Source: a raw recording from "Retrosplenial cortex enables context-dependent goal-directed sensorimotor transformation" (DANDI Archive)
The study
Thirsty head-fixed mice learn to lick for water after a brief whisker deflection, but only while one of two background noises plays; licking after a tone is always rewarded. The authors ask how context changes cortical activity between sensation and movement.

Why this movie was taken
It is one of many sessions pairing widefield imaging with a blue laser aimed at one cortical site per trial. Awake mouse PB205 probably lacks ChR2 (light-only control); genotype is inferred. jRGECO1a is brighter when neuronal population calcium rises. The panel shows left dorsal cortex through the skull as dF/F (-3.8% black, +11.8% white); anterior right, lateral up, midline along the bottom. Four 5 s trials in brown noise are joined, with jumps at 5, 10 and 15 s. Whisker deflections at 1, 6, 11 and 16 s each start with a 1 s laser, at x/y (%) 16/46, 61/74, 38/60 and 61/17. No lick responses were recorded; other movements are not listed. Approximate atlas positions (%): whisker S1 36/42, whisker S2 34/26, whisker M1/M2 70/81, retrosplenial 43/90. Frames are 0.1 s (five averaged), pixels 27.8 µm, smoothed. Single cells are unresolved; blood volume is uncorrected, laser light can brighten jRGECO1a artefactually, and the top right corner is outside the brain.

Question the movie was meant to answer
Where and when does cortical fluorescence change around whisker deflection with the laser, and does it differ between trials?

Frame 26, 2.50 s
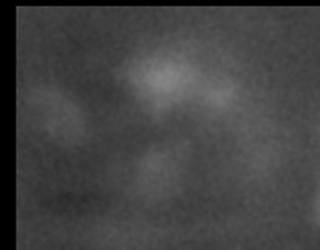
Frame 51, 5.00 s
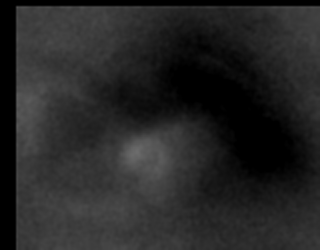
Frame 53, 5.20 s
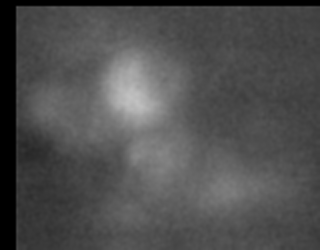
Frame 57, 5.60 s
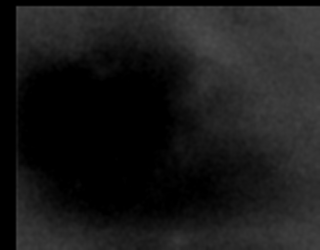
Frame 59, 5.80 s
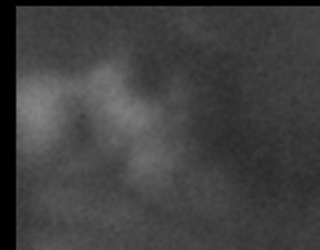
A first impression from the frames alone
The laser foci and the main S1-frontal foci share one lateral offset from the listed positions. Seen: by eye on the sheets, the glows centre near 12/39, 62/70, 36/53 and 60/11 (x/y %), against listed sites 16/46, 61/74, 38/60 and 61/17. All four lie about 4-7% of panel height lateral. The paired spontaneous foci at 5.2 and 17.0 s lie near 40/34 and 71/74, against listed whisker S1 36/42 and whisker M1/M2 70/81, so they are displaced laterally by about the same amount. Inference: if laser sites and atlas positions share one registration, foci that my notes placed 'just anterior to whisker S1' or 'beside whisker motor cortex' may be whisker S1 and whisker motor cortex themselves. The finding that listed whisker areas were inconsistent after touch would then partly reflect misplaced regions. The cause could be a coordinate error, brain curvature or beam tilt.

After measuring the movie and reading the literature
Laser spots off target; map shift not supported
In this mouse all four blue-light glows lie 0.25-0.5 mm to the side of their listed sites, but in the two other mice with a readable touch response the touch spot did not share the laser's offset, so the laser error alone is no reason to move the brain map; this mouse's own touch map could not be read.

The first reader joined two things: laser glows lateral to their listed sites, and S1 and frontal foci lateral to their atlas points by about the same amount. The first holds. The inference that both share one registration is not supported, but in this mouse it could not be tested directly: its seven whisker trials give no significant touch focus.

Blue light brightens jRGECO1a without calcium (PMC4846379; local glow in this study's controls), so the glow marks where light reached cortex. All four glows here fit 0.25-0.51 mm lateral of the listed sites, with AP errors of at most 0.14 mm. Seven of seven fitted sites in this mouse are lateral; only one of five usable sites in PB206 is. The same fit recovers synthetic spots without bias. One mistake common to all listed percentages therefore cannot be the whole cause. A mouse-specific mismatch between the galvo grid, 'calibrated to bregma', and the aligned images is my inference; calibration, tilt and image alignment were not separated.

Does the map move with the laser? In PB185 three of three laser sites are 0.33-0.37 mm lateral, but touch foci in two trials lie at y=41.6 and 42.4 against listed S1 at 42, not the 36-37 predicted. PB189 agrees, with one laser site and two trials (y=45.6, 43.6). These foci pass a random-frame null at the listed point (p=0.018 and 0.003) but only narrowly after search correction (0.04-0.06). That is 0 of 2 mice sharing the offset: enough against a general rule, not enough to exclude it in PB205.

In PB205 some measurements favour the reader. The frontal foci at 5.2 and 17.0 s are 0.32-0.38 mm lateral with little AP error. A weak post-touch focus, positive in five of seven trials, lies near (45,29), but is not significant after search correction (p=0.10-0.18) and would be about 0.8 mm anterior as well as lateral, unlike the lasers. The S1 foci also have an anterior shift of 0.4-0.6 mm. In the 17 s event the S1 focus begins near the listed point, (35.0,40.4) in frame 169, and moves to (50.6,34.4) by frame 173, with neighbouring frames overlapping by 51-89%. So at least there the displacement depends on the moment chosen. Why it moves, for example face or whisker movement, is untested.

Shifting the S1 region 6% laterally does not rescue the missing touch response (p=0.78). Targeting error from bregma is well known (PMC10016058), and the Figure 3D legend indicates that functional centres were compared with the grid. What remains is a calibration caution about a few sites in four mice, not biology.

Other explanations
1. One registration error shared by laser and atlas (the finding's reading). For: both frontal foci match the laser vector, and the S1 foci lie lateral; the weak PB205 post-touch focus is also lateral. Against: 0 of 2 readable mice share it; S1 foci carry an anterior shift that the lasers lack; the 17 s focus passes close to the unshifted S1 point. About 15% in PB205; contradicted as a general rule by PB185 and, weakly, PB189.
2. A rounding or conversion error in the listed percentages. For: lateral in 3 of 4 mice. Against: 1 of 5 in PB206 with the same grid. Cannot be the whole cause; about 20% as a contributor.
3. Curvature, head roll or beam tilt. For: the offset varies with site; the head is held at 30 degrees. Against: in PB205 it is largest near the midline, where I would expect curvature to matter least (inference). Untested; about 25% as a contributor. It could differ between mice through mounting.
4. Biased centroids. Against: synthetic spots are recovered without bias. For: estimates at (16,60), (49,17) and (61,17) vary with method. The synthetic spots were symmetric, so asymmetric light spread is untested. About 5% for the mean offset.
5. Processing. Averaging five frames, 0.8 px smoothing and baseline subtraction cannot move a spot by 10-20 px; trial splices were not crossed by the fits. The blank borders differ between PB205 and PB206 by 2 px, 0.06 mm. The authors' image alignment, if wrong for a mouse, could give an offset; not tested without raw landmarks.

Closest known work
Nearest: PMC10016058 (opened): bregma-based targeting is inaccurate for functionally mapped auditory cortex, with up to 1 mm variation between mice; same class of problem, but about biological position, not laser placement. PMC13313688 (opened): same data; reports the local glow and a functional-centre comparison with the grid; no laser-offset measurement found. PMC5798595 (opened): galvo grid aligned to bregma on left cortex and compared with bregma-aligned sensory maps, described as a good match across four mice; no spot offset in the passages read. PMC4846379 (opened): jRGECO1a brightens under blue light without calcium, which makes the glow a position marker. PMC5982607 (search abstract only): planar camera-galvo calibration is not sufficiently accurate on non-planar objects. Left as new: only the size of the spot offset in these files, which is a technical detail.

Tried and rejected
Edge-only laser estimate: failed at site 4 because a cortical event began at the same time. Gaussian fit at PB205 (49,17) did not converge; PB206 (94,89) was degenerate (width 94 px); both left out in a check, though a check included them (PB205 mean 0.37 mm over 8; PB206 0.01 mm over 6). PB205 touch map: nothing at listed or 6%-lateral S1; the 6%-lateral point is higher than the listed one in 4 of 7 trials, by little on average (-0.09 v -0.11); weak focus near (45,29) not significant after search correction. PB206 touch map: no significant focus (search-corrected p=0.08-0.10; best near (42,49)). PB185 second trial is weaker (94th percentile at S1, 82nd at S2). Spontaneous-activity landmarks between mice: contaminated by borders and vessels, not used. A PB185 laser-trial estimate in a check snapped to the glow; the local maximum in a check was used. Linear offset model: 0.16 mm residual, not interpreted.

